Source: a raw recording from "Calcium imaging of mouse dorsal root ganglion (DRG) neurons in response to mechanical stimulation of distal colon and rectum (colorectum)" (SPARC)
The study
Mouse colorectum, spinal nerves and DRGs (T12 to S1) are kept alive ex vivo, still connected, in warm Krebs solution. The authors test which neurons respond to mechanical and chemical stimulation of the colorectum, and where they lie.

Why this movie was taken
It is one of many ganglion recordings (several levels, mice and stimuli), not chosen for what it shows. It films the L6 DRG of a female mouse, 14.8 weeks, saline group. VGLUT2 sensory neurons express GCaMP6f (brighter when calcium rises); only a small share serve the colon. The stimulus, read from the file name, is probably graded distension (15 to 60 mmHg steps); onset times are not recorded. Top: widefield fluorescence, reduced in size. Bottom: same field, aligned, each spot's rise over its baseline relative to its surroundings (black none, white 4%), lightly smoothed. It hides field-wide changes; focus shifts, movement or debris can light it up, and rings or crescents are probably dust. 175 frames over about 35 s (timing from this mouse's other recordings); one frame in 12 kept, so brief events can be missed. Scale unknown.

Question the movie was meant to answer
Do any neurons in this ganglion change calcium during the recording, and if so, which and when?

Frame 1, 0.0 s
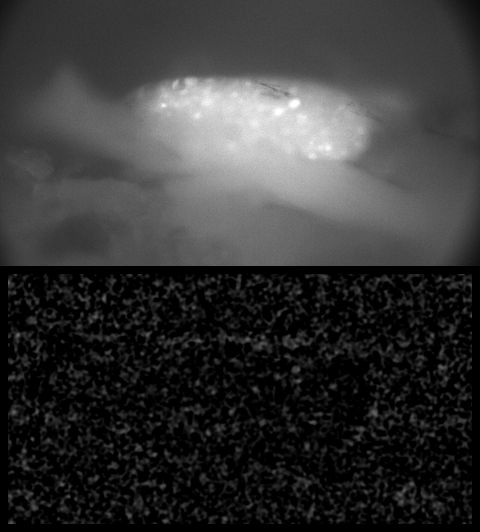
The L6 dorsal root ganglion holds the cell bodies of sensory neurons whose axons run out to the pelvic viscera, hindlimb and skin, and in to the spinal cord. Here it glows as an elongated body, continuous with dimmer, blurred tissue that is probably nerve and root. In other work, L6 and S1 ganglia supply the colorectum mainly through the pelvic nerve. Stretch of the gut wall opens mechanosensitive channels in the endings, spikes travel to the ganglion and invade the soma, and voltage-gated calcium channels open there. GCaMP6f reports that calcium entry, rising within tens to hundreds of milliseconds and fading over about a second or less after brief firing, so sustained firing should be easier to catch in these sparse frames. Graded distension would recruit low-threshold afferents first and high-threshold ones later, but only in the few colonic neurons.

At this moment the ganglion appears to be at rest. Several somata already shine, notably near the upper edge and in a cluster at the lower end, but the rise map shows only weak speckle, inside the ganglion and outside it. Their brightness therefore probably reflects strong GCaMP expression, high resting calcium or injury, rather than a response. Faint spots near the bright upper-edge soma are too weak to call activity.

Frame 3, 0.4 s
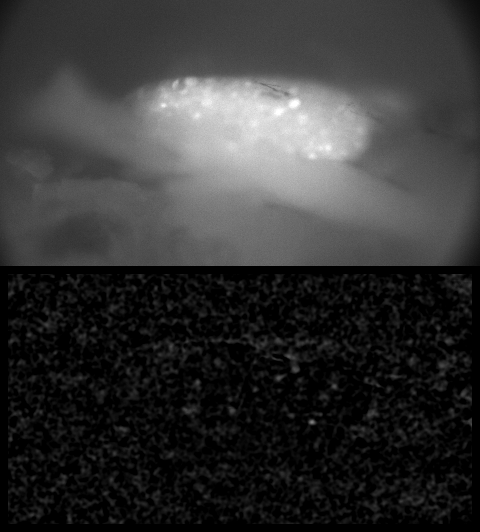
The ganglion still looks essentially at rest, with no soma showing a convincing calcium transient. The strongest candidate is one neuron on the lower margin, in the bright cluster at that end. It was barely above the speckle at first, and its small rise persists and is a little clearer by 0.4 s. A few spikes or a slow upward drift in resting calcium could produce this, but the rise remains weak and the soma looks little different in the raw fluorescence.

Faint signal also lies on the bright soma near the upper edge, yet the dark strands beside it light up as thin lines. Those strands should not report calcium, so a slight tissue or focus shift probably explains that signal and may contribute to the lower neuron's too. Without a known stimulus time, neither can be tied to distension.

One correction: kept frames are about 0.2 s apart, so a transient lasting most of a second should span several of them.

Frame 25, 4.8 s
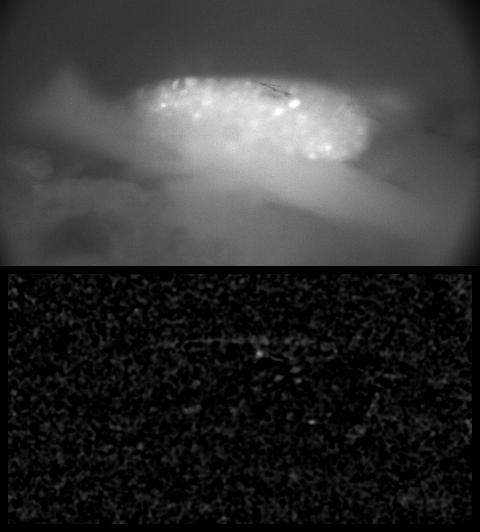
Two neurons probably fire in turn while the ganglion lies still. The first sits just interior to the bright upper soma. Its signal climbs unevenly from about 2.4 s, peaks near 4.2 s at roughly 2% above its earlier level, and has fallen by about half at 4.8 s. That course suits scattered spikes adding calcium until clearance wins. The second lies near the upper edge, at the end of a dark strand. It is absent at 4.4 s, appears at 4.6 s and is compact and clear by 4.8 s, a rise of about 2.5% relative to its surroundings that suits a short burst invading the soma.

The tissue moves by less than a hundredth of a soma's width over these seconds, so displacement is a poor explanation for either rise, even beside the strand. Whether anything in the gut drives them is unknown; spontaneous firing is equally possible.

The neuron on the lower margin keeps its small rise throughout, with no clear peak or decay, and two faint spots at the bright upper soma and the ganglion's upper border line also linger. Those steady signals favour a slow offset from baseline over spikes. No broader recruitment is visible.

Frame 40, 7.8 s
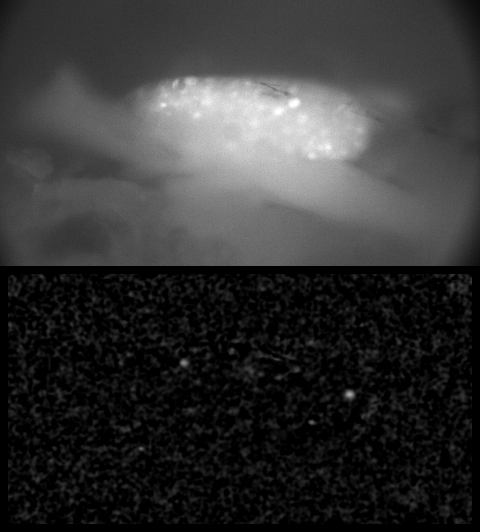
Two neurons at opposite ends begin to fire almost together, just after the ganglion makes a small, sustained shift that could be the pull of a filling gut. The shift, about a twentieth of a soma's width, starts near 6.4 s and is complete by 7.0 s. One soma lies near the lower cluster, slightly toward the interior; the other sits among the bright somata at the opposite end. Both emerge around 7 s and are compact by 7.8 s, each up by about 2.5 to 3% with neighbours dark. A shift this small would alter these somata by only about 0.3%, so calcium entry during repeated spikes is the better reading. A third soma, on the upper edge clear of the strands, starts to rise from about 7.4 s.

The neuron beside the strands fired twice. It dims to about a third by 6.0 s, jumps by 3 to 4% at 6.2 s, then fades over about 1.5 s, a fast rise and slow decay typical of GCaMP6f after a burst. Both of its rises begin before the tissue moves, which favours calcium over displacement.

The lower-margin neuron keeps its small steady offset.

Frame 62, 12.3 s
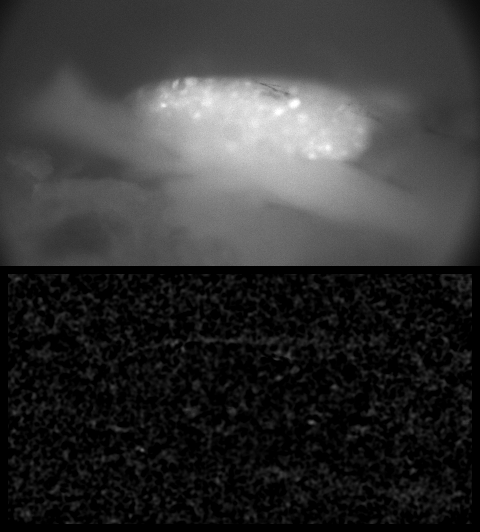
Two neurons fire through most of a sustained displacement of the ganglion and fall silent together as the tissue slips back. The neuron near the lower cluster stays raised, with small dips, to about 11.3 s. The upper-edge neuron, clear of the strands, strengthens from 7.8 s to its brightest around 10 to 10.5 s. Both then drop to near baseline by about 12 s. The ganglion returns over the same moments, after roughly 4.8 s displaced. Small shifts change these two somata far less than the 3 to 5% seen, so the movement is more likely a sign of their drive than its imitation. In this laboratory's earlier ex vivo work, the colorectum was distended in computer-controlled 5 s steps (PMC6513768), so these neurons may be following one such step. GCaMP6f decays too quickly for one early burst to explain several seconds of signal, so they probably kept spiking.

The partner at the opposite end behaves differently: it fades by about 9 s and only flickers again near 10.7 s. Another soma, toward the lower-cluster end from the bright upper soma, rises from 8.2 s, peaks at 9.5 s and is gone by about 10.3 s. Different adaptation among afferents would fit. The lower-margin offset persists.

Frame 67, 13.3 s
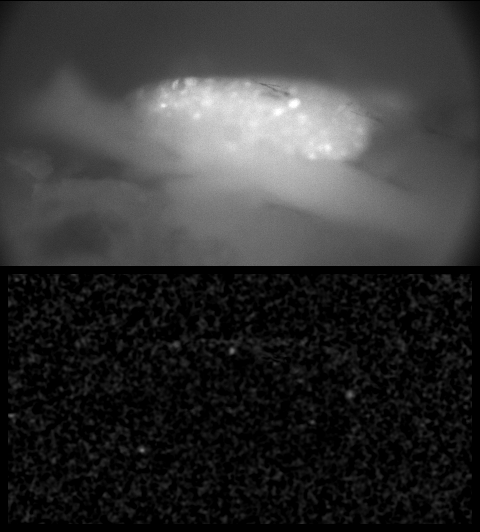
The two sustained responders start again as the ganglion is displaced a second time, which strengthens the case that something pulling on the tissue also drives them. The new shift begins at 12.9 s and reaches about an eighth of a soma's width by 13.1 s, twice the size of the first. The upper-edge neuron emerges from 12.9 s, and the neuron near the lower cluster appears at 13.1 s and is still strengthening at 13.3 s. Each soma lies at the same place as before, so these are probably the same two cells firing again after about a second of quiet. Movement alone is a poor cause, because shifts of this size barely alter either soma.

A spot in the middle of the ganglion is faint at 12.7 s, clearest at 12.9 s and gone by 13.3 s. One or a few spikes could produce it, but it peaks in the frame when the tissue moves and hardly changes the raw fluorescence, so it is only a candidate.

The lower-margin neuron's offset weakens a little. A compact spot outside the ganglion, in the dim tissue beside it, stays in one place and is probably movement or debris, a caution that compactness alone does not prove firing.

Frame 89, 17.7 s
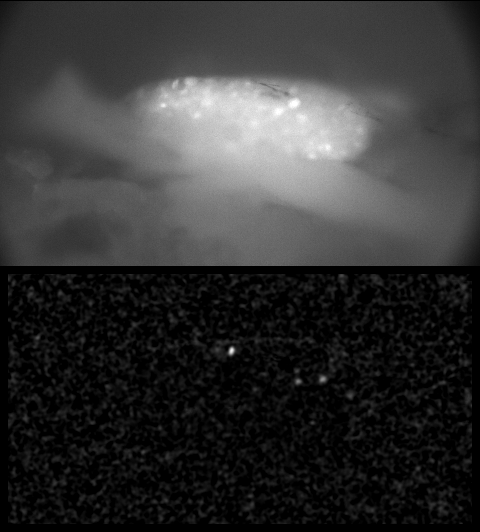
At least four neurons are active during a second, larger hold of the ganglion, but each follows its own rhythm. The tissue stays displaced throughout, drifting from about an eighth to a sixth of a soma's width. The upper-edge neuron stays raised, dips near 14.5 and 16.3 s, then climbs to its strongest level by 17.7 s, about 5% up. The neuron near the lower cluster weakens to a trace at 14.1 s, is strong from 14.7 to 16.5 s, is nearly gone by 17.3 s and flickers weakly at 17.7 s. Two more, just interior to the bright upper soma and between it and the lower-cluster end, show together around 14.3 to 14.7 s. The second of these disappears by 15.3 s and returns from about 16.3 s, followed by its companion, and both are clear at 17.7 s.

Calcium falls between bursts as GCaMP6f recovers, so irregular bursting fits. A common mechanical drive could start these cells without synchronising them, because each ending sits in a different patch of gut wall and adapts differently. Steady displacement cannot produce opposite swings in separate somata. The spot outside the ganglion flickers weakly at the same place, still probably not neuronal.

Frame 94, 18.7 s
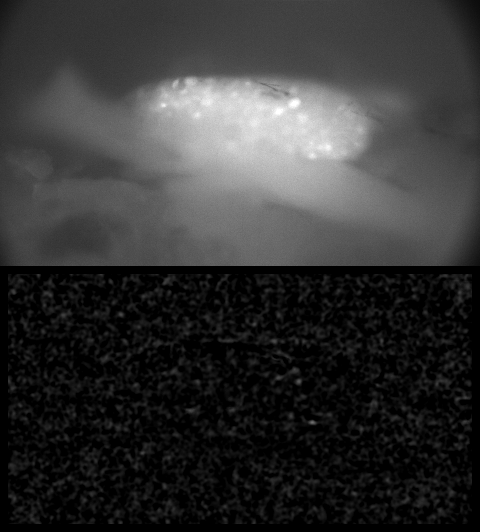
The active neurons fall quiet nearly together as the ganglion slips back, probably because their mechanical drive has ended and pumps and mitochondria are clearing calcium. The tissue returns most of the way between 17.5 and 18.1 s, after about 4.8 s displaced, much as it did around 11 s. The upper-edge neuron is still strong at 17.9 s, clearly weaker by 18.1 s and close to speckle by 18.7 s, a fall over roughly half a second that suits GCaMP6f once spiking stops. The soma toward the lower-cluster end from the bright upper soma drops over the same period. The neuron near the lower cluster loses its last weak signal too.

The companion just interior to the bright upper soma fades more slowly and keeps a weak trace. It lies on the flank of bright tissue where a shift changes brightness more, so that trace is less secure than the other declines. The fall in the upper-edge neuron is ten times what this movement could cause, so it is mainly calcium.

The lower-margin neuron's offset strengthens as the tissue returns, which marks it as displacement rather than firing. No new neuron convincingly starts.

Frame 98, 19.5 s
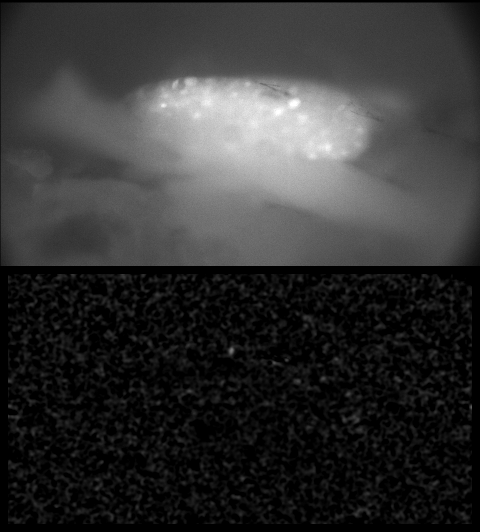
A third displacement of the ganglion arrives, and the upper-edge neuron starts firing with it. The tissue jumps by about a quarter of a soma's width between 19.3 and 19.5 s, more than in either earlier shift. The upper-edge soma is lost in speckle at 18.9 and 19.1 s, faint at 19.3 s and compact by 19.5 s, about 3% up. It lies exactly where the earlier upper-edge responder did, so this is probably the same cell answering a third pull. Its brightness is barely sensitive to small shifts, which favours spikes invading the soma over a movement effect.

Two other earlier responders show faintly at 19.5 s, the neuron near the lower cluster and the one between it and the bright upper soma. Both are still close to speckle and could owe something to the jump. Three somata stirring at one moment would fit a shared mechanical drive reaching several afferents, as stretch of the gut wall should.

The lower-margin neuron's offset and the border line fade from 19.1 s and are nearly gone at 19.5 s, again pointing to displacement. A weak signal just interior to the bright upper soma persists without a clear peak.

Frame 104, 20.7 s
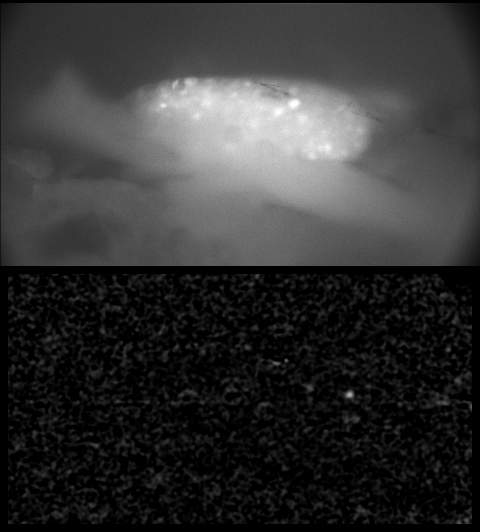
Two neurons respond to the same held displacement in different ways: one fires briefly at its start, the other builds slowly. The ganglion stays displaced by about a third of a soma's width throughout. The upper-edge neuron weakens by 19.9 s and is close to speckle by 20.3 s, although the pull continues, so it has probably adapted or paused. The neuron near the lower cluster is a faint, blurred spot from 19.5 to 19.9 s, becomes compact by 20.3 s and is strongest at 20.7 s, about 3% up. A climb over a second suggests repeated spikes, each adding calcium before the last load is cleared. It lies at the same place as the soma that was active from about 7 to 11 s and again around 15 s, so it is probably the same cell.

The strand signal and a diffuse patch nearby change little while this soma grows, which makes displacement a poor explanation. One soma rising as the other falls does not exclude a shared drive, because afferents differ in threshold and adaptation. The soma between the lower cluster and the bright upper soma also fades after a brief faint rise.

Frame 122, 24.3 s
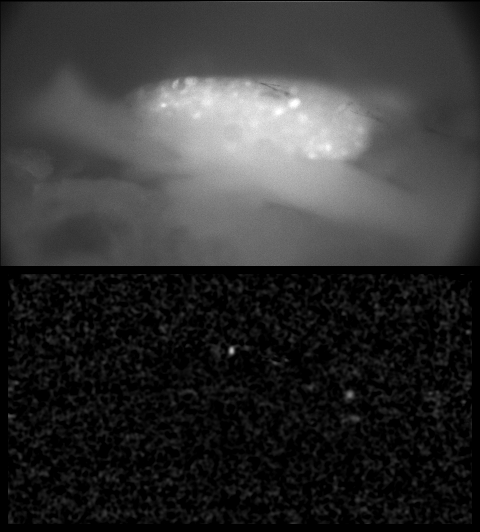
The upper-edge neuron resumes firing late in the third hold, while the neuron near the lower cluster stays active at a varying level. The upper-edge soma begins to rise at about 23 s, climbs for roughly a second and peaks at 24.1 s, more than 4% up. It had been quiet for about two to three seconds. The tissue stays displaced by a steady third of a soma's width during that climb, so movement did not create it; a pause followed by a new burst under continuing stretch is more likely. By 24.3 s the soma is already slightly dimmer.

The neuron near the lower cluster is bright through 21.5 s, falls to about half by 23.1 s, then recovers to a second maximum at 24.1 s. GCaMP6f would have faded completely after one burst, so this cell probably kept spiking more slowly, then sped up with the upper-edge neuron. Their joint rise could reflect a gut contraction added to the stretch, but nothing here records that.

At 24.3 s the ganglion starts to slip back and the strand and border lines weaken. Diffuse patches on either side of the lower-cluster neuron strengthen and weaken with those lines and are probably movement.

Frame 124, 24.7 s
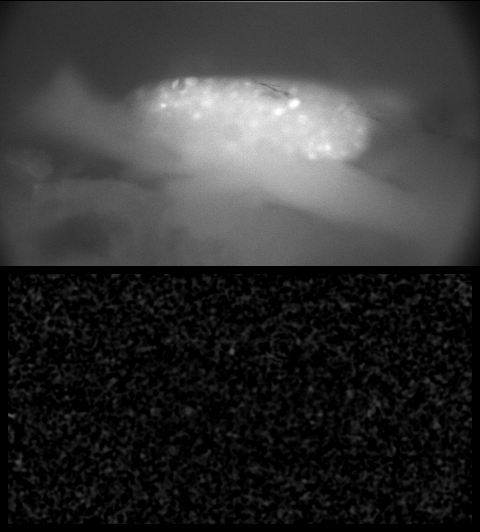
Both active neurons dim together as the third displacement is released, probably because stretch-driven spiking stops and calcium is cleared. The ganglion has come back from a third of a soma's width at 24.1 s to about a tenth by 24.7 s, ending a hold of roughly 4.8 s. Over the same 0.4 s the upper-edge neuron falls from strong to a weak point, and the neuron near the lower cluster from clear to barely above the speckle. Their decline had begun slightly before 24.3 s. This is the third time that both have fallen quiet around a release, at about 11.3, 18 and now 24.3 s, which makes coincidence less likely.

A fall this quick is possible for GCaMP6f once spikes cease. Movement could hasten it, because the strand lines change form, but the earlier small shifts showed that these two somata are little affected by position. The diffuse patch below the second neuron has vanished by 24.5 s while that soma is still visible, so the two are separate signals. No new neuron convincingly starts firing.

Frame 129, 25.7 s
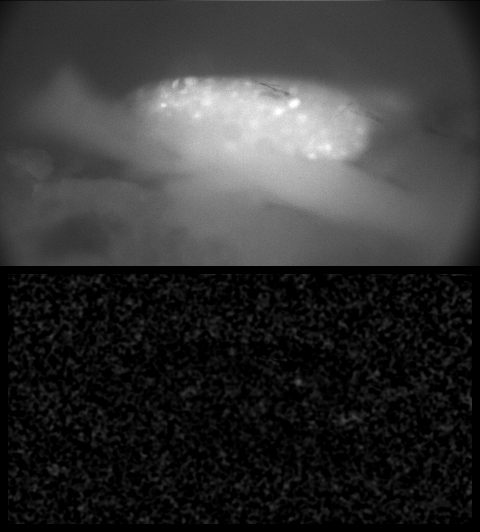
The neuron just interior to the bright upper soma probably fires a brief burst while the ganglion is back near its resting position. Its soma is barely separable from speckle at 24.9 s, clear and compact by 25.3 s, brightest at 25.5 s and already weaker by 25.7 s. This quick rise and early decline suit a few spikes, with calcium entry soon outpaced by clearance. It lies exactly where the neuron seen at 4.2 and 17.7 s lies, so it is probably the same cell. The tissue is within about a fiftieth of a soma's width of its starting position and steady here, so a shift is unlikely to make the spot, although the ganglion's upper border also lights up faintly.

Firing at rest, between two holds, suggests that this neuron is not simply following the displacement. It may be spontaneously active or answer something else in the gut wall.

The upper-edge neuron is down to a faint trace from 24.9 s, and the neuron near the lower cluster is lost by 25.3 s, completing their decline. A diffuse patch near the lower-cluster margin appears only at 25.7 s and is probably movement.

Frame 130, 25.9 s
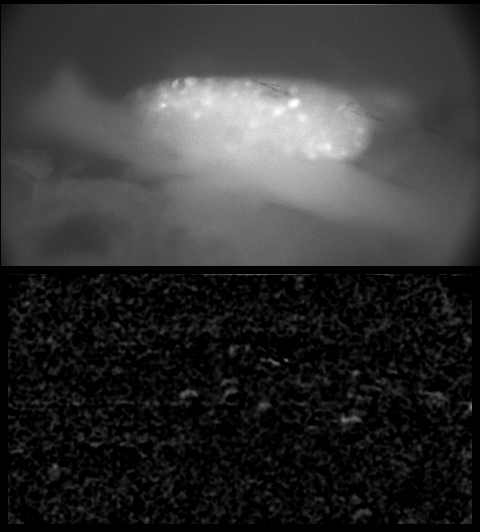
A fourth and much larger pull moves the whole ganglion, probably another distension of the gut reaching it through the attached nerve. In one 0.2 s step the tissue jumps by about half a soma's width, toward the side of its upper border. Earlier shifts began near 6.4, 13.0 and 19.4 s, so this one keeps the same spacing of about 6.5 s and continues their growth in size. A regular, stepwise series points to a programmed stimulus rather than bath flow or handling. In this laboratory's earlier ex vivo work, distension was applied as 5 s steps at four pressures (PMC6513768).

The upper-edge neuron brightens slightly, but no neuron convincingly starts firing yet. The dark strands light up in the same frame, with arcs and patches inside the ganglion and in the dim tissue beyond it. Spikes would raise GCaMP6f in compact somata, not in strands and non-neuronal tissue together, so these signals are displacement. The patch at the lower-cluster margin becomes a crescent along the border for the same reason.

The neuron just interior to the bright upper soma is lost in speckle; the jump may have hidden its last signal.

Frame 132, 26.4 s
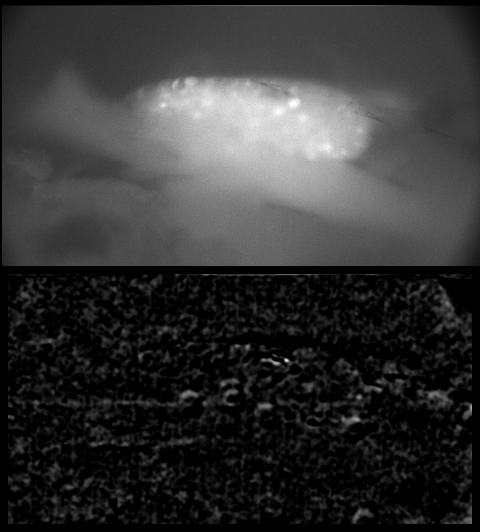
The neuron near the lower cluster probably fires a brief burst at the start of the fourth hold, while the ganglion is still settling into its new position. Its soma rises at 25.9 s, peaks at 26.1 s and is already weaker by 26.4 s. The upper-edge neuron shows a similar, less certain rise and fall. Both lie where those responders fired before. Their decline while the tissue moves a little further, to about two thirds of a soma's width, argues against displacement, whose signals are still growing. Even so, both rises are weak, and movement this large makes them less secure than the earlier ones.

Nearly everything else is displacement. The dark strands brighten, and long faint lines appear along the dim nerve or root tissue beyond the ganglion, which calcium entry into somata would not produce. Arcs within the ganglion sharpen while keeping their shape, as dust fixed in the optics would after the tissue moves beneath it, and the crescent at the lower-cluster margin strengthens with them. A second small spot close to the lower-cluster neuron persists beside shifting strands and is only a candidate. Other firing could be hidden.

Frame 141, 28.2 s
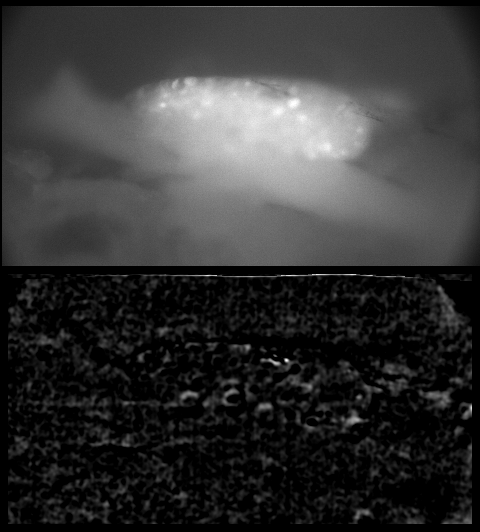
The neuron just interior to the bright upper soma probably fires again under the cover of the displacement. Its soma brightens from about 27.6 s to 28.2 s, at the same place as its flash at 25.5 s, while the signals around it hold almost constant. A gradual rise of 1 to 2% over half a second suits a few spikes, and steady displacement would not make one soma change alone. It was also active while the ganglion lay at rest, so this rise need not be driven by stretch.

The ganglion itself stays displaced by about three quarters of a soma's width, still creeping slightly. The bright strand lines, the arcs and the lower-cluster crescent keep nearly the same form, and dark hollows sit beside several of them, as expected when bright somata move off their baseline positions. A separate faint patch between that neuron and the lower cluster also persists from 26.6 s with a flat course, which favours displacement.

The neuron near the lower cluster fades to speckle by about 27.2 s, although the pull continues, so its burst at the start was brief. The upper-edge neuron keeps only a weak, slowly fading signal. Weak firing elsewhere could be hidden.

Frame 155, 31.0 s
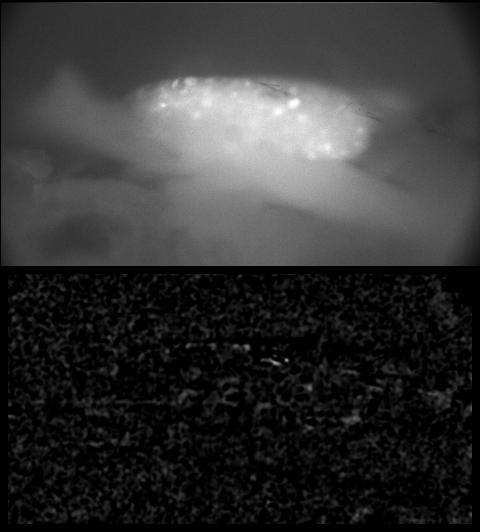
The ganglion is held for about five seconds and then released, sliding most of the way back between 30.6 and 31.0 s. Until then the strand lines, the arcs and the lower-cluster crescent barely change; by 31.0 s they have weakened together, along with the lines in the tissue beyond the ganglion. Calcium clearance would let each soma fade on its own course and would not dim strands and non-neuronal tissue in the same step, so displacement explains nearly all of them. A hold as long as the three before it, and larger, suggests the last step of a graded distension.

The neuron just interior to the bright upper soma fades by about 29 s, completing a rise and fall of little more than a second, as GCaMP6f would report after a few spikes. Around 30.2 to 30.6 s that soma, the upper-edge neuron and the neuron near the lower cluster brighten weakly together. A last shared burst is possible, but the crescent strengthens slightly in the same frames, so a small shift may be responsible.

At 31.0 s a compact spot stands out between the interior neuron and the lower cluster. It lies beside that neuron rather than on it, and was part of a patch that stayed flat throughout the hold, so it is probably a residue of displacement.

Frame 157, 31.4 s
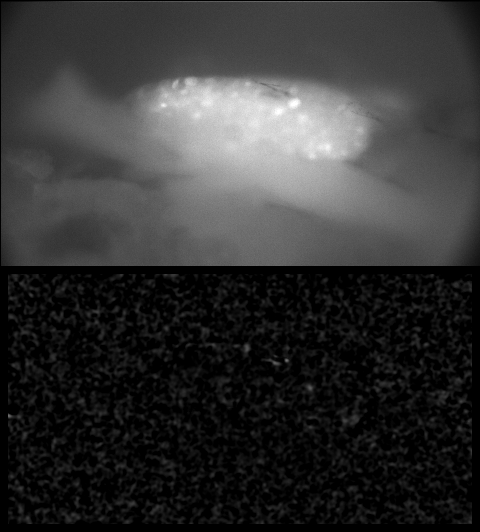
The ganglion continues to settle back, and no earlier responder is firing visibly. The strand lines dim by 31.4 s, while the lower-cluster crescent and the arcs are almost gone. Their shared loss fits tissue returning toward its baseline position better than calcium clearance.

Two small signals outlast the rest, but neither sits on a neuron seen to fire. The spot between the bright upper soma and the lower cluster is about one and a half soma widths from the neuron that flashed at 25.5 s. It also lit up whenever the ganglion was strongly displaced, and it is fading without any fresh rise. Along the upper edge, the chain of border signals shrinks to one compact spot, about two soma widths from the upper-edge responder and likewise part of the displacement pattern. Low-level firing in other cells could sustain either, but the tissue is still about an eighth of a soma's width from its starting position, so displacement is the simpler reading.

The upper-edge neuron and the neuron near the lower cluster fall into speckle, as they did after each earlier release. No recruitment appears.

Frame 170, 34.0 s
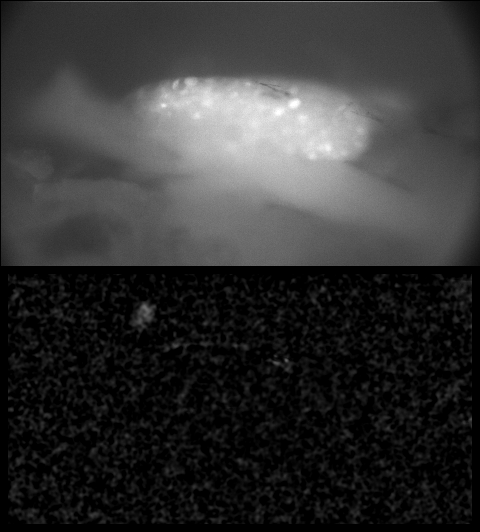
The ganglion falls quiet, with no neuron convincingly starting to fire. The two weak signals left at 31.4 s, between the bright upper soma and the lower cluster and on the upper edge, fade into the speckle by about 32.2 s. Calcium clearance after a few last spikes would allow this, but their shared loss while the tissue was still settling points more to displacement.

The strongest new signal is not neuronal. A compact, soma-sized spot enters beyond the ganglion at 31.6 s and drifts steadily toward its upper border, broadening as it goes. A firing soma would brighten and fade in place, so this is probably debris carried by the Krebs flow, perhaps leaving focus. It has not reached the ganglion, so it cannot explain the earlier responses there.

The upper border line faintly returns by 34.0 s while the strands keep weak signal, so a small shift persists and could hide weak firing.

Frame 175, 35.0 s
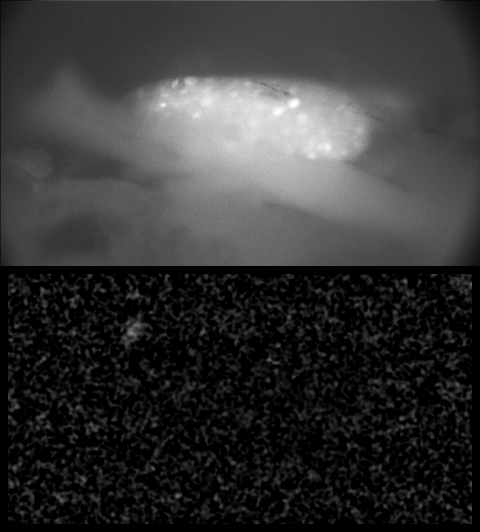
The ganglion ends the recording quiet, with no soma convincingly raising its calcium. The earlier responders stay within the speckle, so they have probably stopped firing or fire too weakly for GCaMP6f to report here. The upper border line is lost by 34.4 s and the strand signal weakens by 35.0 s, so the tissue is settling close to its starting position. That makes the silence more trustworthy than during the displacement. Speckle strengthens everywhere at 35.0 s, inside and outside the ganglion, which points to noise rather than firing.

The spot beyond the ganglion keeps drifting toward the end opposite the lower cluster, still short of the border, again as debris would.

Overall, two neurons, one on the upper edge and one near the lower cluster, probably fired in step with the first three of four growing displacements, each about five seconds long, and at most weakly in the fourth. They were quiet between them. The displacements probably mark a graded distension, although no pressure was recorded. The neuron beside the strands, and the one just interior to the bright upper soma, also fired outside those periods, so not all activity here follows stretch.

